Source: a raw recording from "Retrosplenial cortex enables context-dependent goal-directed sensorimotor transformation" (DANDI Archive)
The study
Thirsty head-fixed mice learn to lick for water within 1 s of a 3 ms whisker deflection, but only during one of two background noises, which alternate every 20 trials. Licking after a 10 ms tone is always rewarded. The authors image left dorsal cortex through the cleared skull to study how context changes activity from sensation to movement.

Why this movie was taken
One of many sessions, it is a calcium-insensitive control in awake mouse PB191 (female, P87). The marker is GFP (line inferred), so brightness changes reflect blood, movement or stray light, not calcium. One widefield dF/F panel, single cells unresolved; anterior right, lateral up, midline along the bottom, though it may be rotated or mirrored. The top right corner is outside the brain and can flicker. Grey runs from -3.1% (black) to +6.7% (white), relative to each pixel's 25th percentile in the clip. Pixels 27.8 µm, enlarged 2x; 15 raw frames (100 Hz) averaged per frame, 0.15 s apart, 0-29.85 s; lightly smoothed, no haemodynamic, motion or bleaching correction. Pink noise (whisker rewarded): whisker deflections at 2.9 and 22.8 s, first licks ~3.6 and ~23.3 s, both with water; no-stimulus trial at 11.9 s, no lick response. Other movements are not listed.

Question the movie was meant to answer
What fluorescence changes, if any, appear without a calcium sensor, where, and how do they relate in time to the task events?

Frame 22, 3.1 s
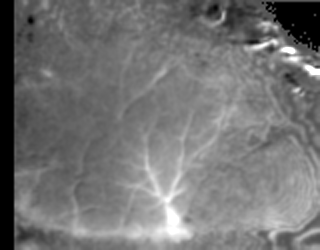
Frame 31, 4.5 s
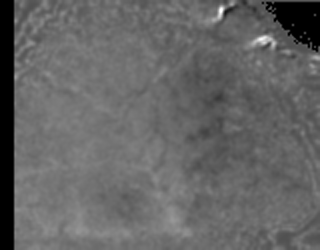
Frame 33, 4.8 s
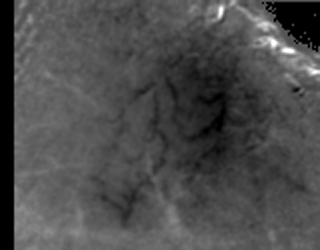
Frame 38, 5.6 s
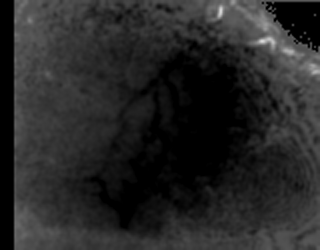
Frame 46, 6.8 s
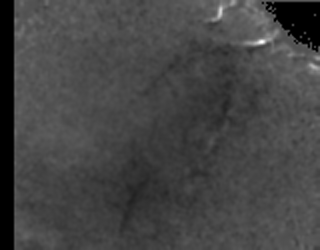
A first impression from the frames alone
Brain or skull displacement passes through the same ordered positions in rewarded and unlisted events. Seen: the border shapes recur in order. A dark border (3.3-4.2, 17.0, 23.9 s) is followed by a hook-shaped streak (4.5, 17.6, 24.6 s), then by a brighter chain of streaks with a small dark spot beside it (4.8, 17.9-18.8, 24.8 s). The rewarded onsets at 3.1 and 22.9 s also look nearly identical. Inference: the unlisted event at 16.5 s probably contains the same motor program as the rewarded licks, such as a lick bout or a bracing and release of the body. If so, the later arteriolar dilation may belong to that program rather than to stimulus or reward. The notes treated these fringe changes as separate movements.

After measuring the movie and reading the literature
Unlisted movement shifts brain image like rewarded licks
In a mouse with no calcium sensor, one unlisted movement between trials shifts the brain image in much the same pattern as two rewarded lick responses, with a similar but not identical return, so it was probably also a lick or jaw movement, although neither lick nor video records were available to test that.

The deciding test could not be run: the clip has no lick trace, video or baseline image, so what the animal did at 16.4 s is untested.

PB191 carries GFP, so brightness reports movement and blood. In 3 of 3 events (two rewarded whisker trials, one unlisted) the skull border and posterolateral corner darken and fringes appear. The state lasts 1.05-1.35 s, and its pattern recurs nowhere else in the clip.

The order is shared more loosely. Whole sequences fit better forward than reversed in 9 of 9 comparisons, but mostly because a held state is followed by a release. Taken alone, the release is forward-ordered in 6 of 6 border and ripple comparisons and uninformative in the corner; the border has no consistent order within the hold. After the unlisted event the tissue overshoots and stays displaced for about 5 s, unlike the first rewarded event, and the second rewarded event starts from there. 'The same ordered positions' is therefore too strong.

The shift goes with lick trials: 7 of 7 in five movies and four mice, against 0 of 11 trials without a lick. It begins before spout contact. With jaw opening reported at 103 ms, jaw or tongue movement is the likely driver; this is inference. Lick-like unlisted events occur in 3 of 5 other movies. In one they recur through a 16 s gap without trials, and licks delay trials, so those were probably licks. At 16.4 s chewing, grooming or bracing remain possible, and passive mechanics may explain much of the ordering.

Antero-lateral darkening follows release in 3 of 3 events, deeper than in event-free windows of the same clip (at most -0.90%), though those are few and overlapping. The unlisted event suggests that stimulus and reward are unnecessary, on n=1. Four shorter lick-like events in other recordings had little darkening, two of them confounded.

Could processing produce this? Averaging 15 frames limits timing to 0.15 s and hides individual licks. Subtracting each pixel's percentile sets signs, and the display clips at black. Excluding clipped pixels, or changing the filter, does not remove the match. The 30 s excerpt limits the main comparison to three events.

PMC12119086 already says licking moves the brain, and PMC8802326 that movement dilates arteries. New is only the within-mouse likeness of an unlisted event to lick trials: a modest warning for such recordings.

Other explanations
1) U is chewing, grooming or bracing, not licking (about 30%). For: larger and longer overshoot than A or B; these movements can use the same muscles. Against: held phase matches lick trials. Decisive test (video, piezo) not available.
2) Passive mechanics: any strong movement would give this held pattern and return (about 35% as main source of the ordering; compatible with 1 and the main view). For: hold-only frames have no consistent border order; most contrast is held versus released; PC1 carries 39-49%. Against: other strong displacements look different (main 121-131; PB191b frames 47-54, r<0.2), as do the main movie's jumps at 8 and 13.8 s; out and return border shapes differ (PC2 about -40 out, -5 to -15 back in A and B).
3) Stimulus, coil or lamp (<3%): 0 of 11 trials without a lick. Small isolated border steps do occur near 3 of 6 no-stimulus trials (z 5.6, 9.3, 10.8) but total change there is 0.12-0.20.
4) Blood volume alone for the fringes (<3%): skull-edge fringes are not vascular. Midline vessels do brighten within one frame (+5.8, +3.1, +7.4%), from motion or venous emptying, untested.
5) Processing: see full report.

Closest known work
PMC12119086 (opened), nearest: GFP control imaging in mice; states that locomotion onset, chewing and licking are, in the authors' experience, the strongest drivers of brain movement relative to skull, and that GFP changes are mainly haemodynamic. Same: lick-related brain movement, separate blood component. Differs: no comparison of displacement sequence between task and unlisted events. Left as new: only the within-mouse match of held pattern and rough order.
PMC8802326 (opened): review; fidgeting and facial movements drive much spontaneous arterial signal. Differs: no displacement sequence.
PMC13313688 (source, opened): jaw timing only.
PMC7332290 (opened): licking-task widefield imaging with 440 nm reference for movement and blood; no ordered displacement in passages read.
PMC7318612 (search result only, not opened): z-motion artefacts with motor behaviour.

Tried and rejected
Absolute displacement: impossible, no baseline image. Identical path: rejected (overshoot, dwell and starting state differ). Ordered positions within the hold: not supported for the border. Rewarded onsets specially alike: not supported. Fixed displacement-to-dilation link: not supported. First attempt at PB191b ordering was invalid because a single dark glitch frame (101) removed the pixels by clipping; rerun without it. Inter-trial gap as proof of licking at U: rejected, borderline. Literature searches for abdomen-driven or lick-driven displacement found nothing closer.

